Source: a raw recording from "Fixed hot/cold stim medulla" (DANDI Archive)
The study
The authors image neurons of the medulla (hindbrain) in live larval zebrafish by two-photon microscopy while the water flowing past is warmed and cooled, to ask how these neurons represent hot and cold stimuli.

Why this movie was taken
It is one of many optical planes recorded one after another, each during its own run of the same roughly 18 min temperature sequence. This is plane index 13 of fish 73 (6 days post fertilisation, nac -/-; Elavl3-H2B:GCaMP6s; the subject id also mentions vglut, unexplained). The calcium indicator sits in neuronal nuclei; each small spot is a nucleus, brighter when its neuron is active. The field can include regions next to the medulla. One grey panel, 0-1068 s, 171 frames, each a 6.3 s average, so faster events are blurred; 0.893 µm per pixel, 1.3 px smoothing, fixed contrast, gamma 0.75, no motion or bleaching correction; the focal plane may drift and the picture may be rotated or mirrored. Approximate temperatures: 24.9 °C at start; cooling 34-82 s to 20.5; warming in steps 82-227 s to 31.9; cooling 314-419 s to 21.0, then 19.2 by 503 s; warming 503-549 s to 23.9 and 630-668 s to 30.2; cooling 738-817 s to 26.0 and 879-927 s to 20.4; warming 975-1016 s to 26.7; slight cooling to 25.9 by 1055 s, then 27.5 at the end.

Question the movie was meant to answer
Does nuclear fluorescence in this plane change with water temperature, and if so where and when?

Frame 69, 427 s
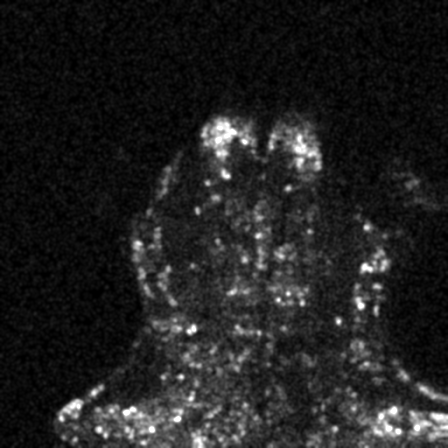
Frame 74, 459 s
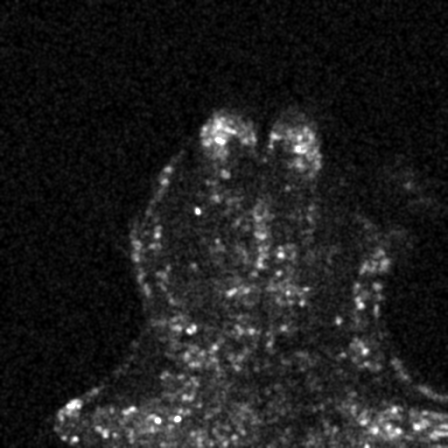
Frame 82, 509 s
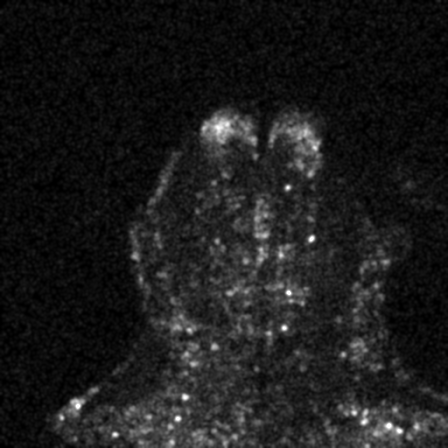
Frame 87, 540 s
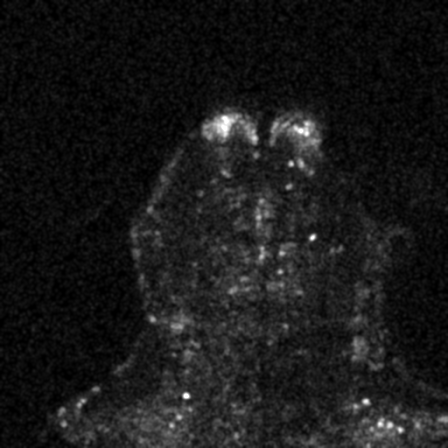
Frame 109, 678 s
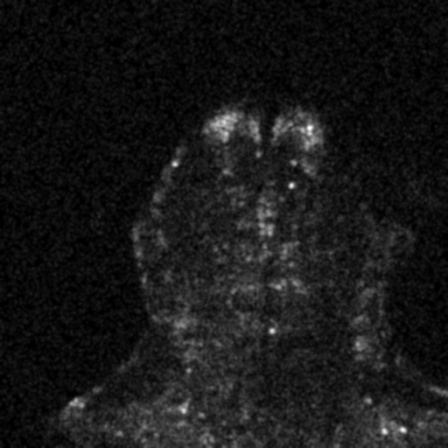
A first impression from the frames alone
Row neurons switch off at the start of warming, while the water is still as cold as when they switched on. By the notes, the rows pass half of their rise near 22 °C in all three deep coolings (69, 408 and 911 s). After 503 s they have lost half of their gain by about 521 s, near 21 °C, and in the last warming they collapse by 993 s at only about 21-22 °C; the sheets show distinct rows at 974 s and haze at 993 s. Nuclear GCaMP6s decays slowly, so a pure cold threshold should leave them bright until the water is warmer than the turn-on point. An off state at or below that point suggests that warming actively suppresses these cells, or that they combine cold with the direction of change. This qualifies the summary's absolute-cold reading. Temperatures are interpolated, and focus shifts in the same steps, so the offset is uncertain.

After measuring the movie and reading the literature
Cold-active fish hindbrain neurons fade as warming starts
Hindbrain neurons that light up in cold water lose half their signal within about 8 to 18 seconds of rewarming, often while it is still colder than when they switched on, but a small thermometer delay could erase the offset, and adaptation to cold is a likelier cause than active silencing by warmth.

Two tests that the claim needs cannot be run here: a small warm step with a hold on each side, and a temperature reading at the fish. Cause is therefore untested.

What is seen: rows of nuclei in the hindbrain of one larval zebrafish brighten below roughly 22 °C and lose half their signal 8-18 s after rewarming begins. On group means the off temperature is below the on temperature in 8 of 9 comparisons. With one common level for rise and fall it holds in 5 of 6 row comparisons and 17 of 23 usable nucleus-episodes, with about half too weak to judge. At matched temperature the lower row is dimmer on warming, strongly after long holds, weakly after the first cooling.

It is not special to the rows: cold cells across the plane, and in three other planes of this fish, do the same. Fish 92 shows it in one of three episodes and fish 90 not at all, so it is not replicated in a second animal.

The offset is small beside the timing error. A thermometer 6 s late, one frame, would cancel or reverse most row offsets; 9 s leaves one of six. Stage drift turns after the nominal second and third warmings in this movie but before the first, so delay is not settled. Temperature is also read from straight segments. Indicator decay, about 4-6 s at the fastest falls, pushes the other way. Frame averaging of 6.3 s, local-ring subtraction and missing motion correction could blur times by a frame but not make the several-fold fall; focus change may add to it, though the lower row was nearly halved by 986 s before the landmark score moved.

Adaptation is the best single guess. It gives the lowest AIC in 19 of 21 fits, and most cold cells weaken during a cold hold in all six movies, even with water flat near 18 °C. But held-out tests support it in only 14 of 24, and with 8 s decay direction-type models win 7 of 8. Non-declining cells of this fish still switch off early in 190 of 288 cases, against 333 of 344 declining ones, and part of that gap is built into the criterion. Decline does not predict off temperature in this plane and does so with the opposite sign in fish 92. The lower row was still climbing before the third warming.

So warming-driven suppression is possible but unproven. Mouse cortex cool cells that adapt and encode change, mouse afferents silenced by warming and insect cool cells make either outcome a new case of a known kind. The record gives no result and no paper was found.

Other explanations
1. Sensor delay or interpolation error (about 30%). It gives exactly this sign, and 6-9 s is enough to cancel most row offsets. For: y drift breaks 8 s before the nominal first warming in this movie (10-14 s in planes 8 and 10, 8 s in fish 92); neuropil and drift correlate best when they lead the sensor by 4-12 s; the 975-1016 s ramp has an extra knot in this record and none in plane 8. Against: in the second and third warmings drift breaks 6-14 s after the nominal start in this movie; a fixed lag does not explain the decline in the hold, and lead fits worse than adaptation in 20 of 21 fits, the exception being none for the population (lead is never the best model); the indicator's own 4-6 s decay offsets part of any delay.
2. Direction sensitivity, warming suppresses the cells (about 25%). For: best AIC for upper row and lateral nucleus at 8 s decay (R2 0.77, 0.85); direction or gate models win 8 of 24 held-out tests, 7 of them at 8 s; non-declining cells also turn off early. Against: loses at 0-4 s decay in 15 of 16 held-out tests, and the fastest falls suggest 4-6 s; no repeat in fish 92.
3. Focus shift (about 5%). Landmark correlation with the warm template changes from 0.74-0.78 to 0.88-0.90 in both long warmings, in step with loss at 515-527 s and 998 s, so it may contribute. Against: signal nearly halved by 986 s with the score unchanged (0.78, 0.77).
4. Direct thermal dimming of the indicator: haze changes about 20%, row contrast several-fold; does not explain a difference at equal temperature.

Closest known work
Nearest: PMC9946826 (opened, passages), mouse cortex: cool responses are transient or sustained and encode relative change, warm encodes absolute temperature; similar features in afferents and spinal cord are stated. Same: cooling cells adapt and are not plain thermometers. Differs: mouse, 2 s and 10 s skin stimuli, cortex.
PMC7272120 (opened, passages), mouse C-fibres: warming suppresses ongoing cool-driven firing. Differs: periphery; off not compared with on temperature.
PMC4843090 (opened, passages) and PMC4851551 (opened, passages): insect cool receptors rise with cooling and fall with warming. Differs: invertebrate periphery.
Left as new: only that cold-active nuclei in the medulla plane of one larval zebrafish fade early on rewarming. Zebrafish heat work recalled from memory was not found or checked.

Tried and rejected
Against or inconclusive: background, neuropil and drift as thermometers (lags too coarse). Drift break times disagree: plane 0 y breaks 30 s late in all three, fish 90 x breaks 16 s early in the second warming. Fish 90 gave 9 usable cells with off 4.4 °C above on. Midline, third-row and lateral groups behave like the rows, so the rows are not special. Per-cell link from decline to off temperature failed in the main plane and reversed in fish 92. Common-level test made the upper row in cooling 1 positive. Landmark focus score ambiguous in the second warming. Formal deconvolution was replaced by forward models at 0, 4 and 8 s decay, since frames are 6.3 s. Correction: an earlier draft said adaptation won 18 of 21 AIC fits; the count is 19 of 21.

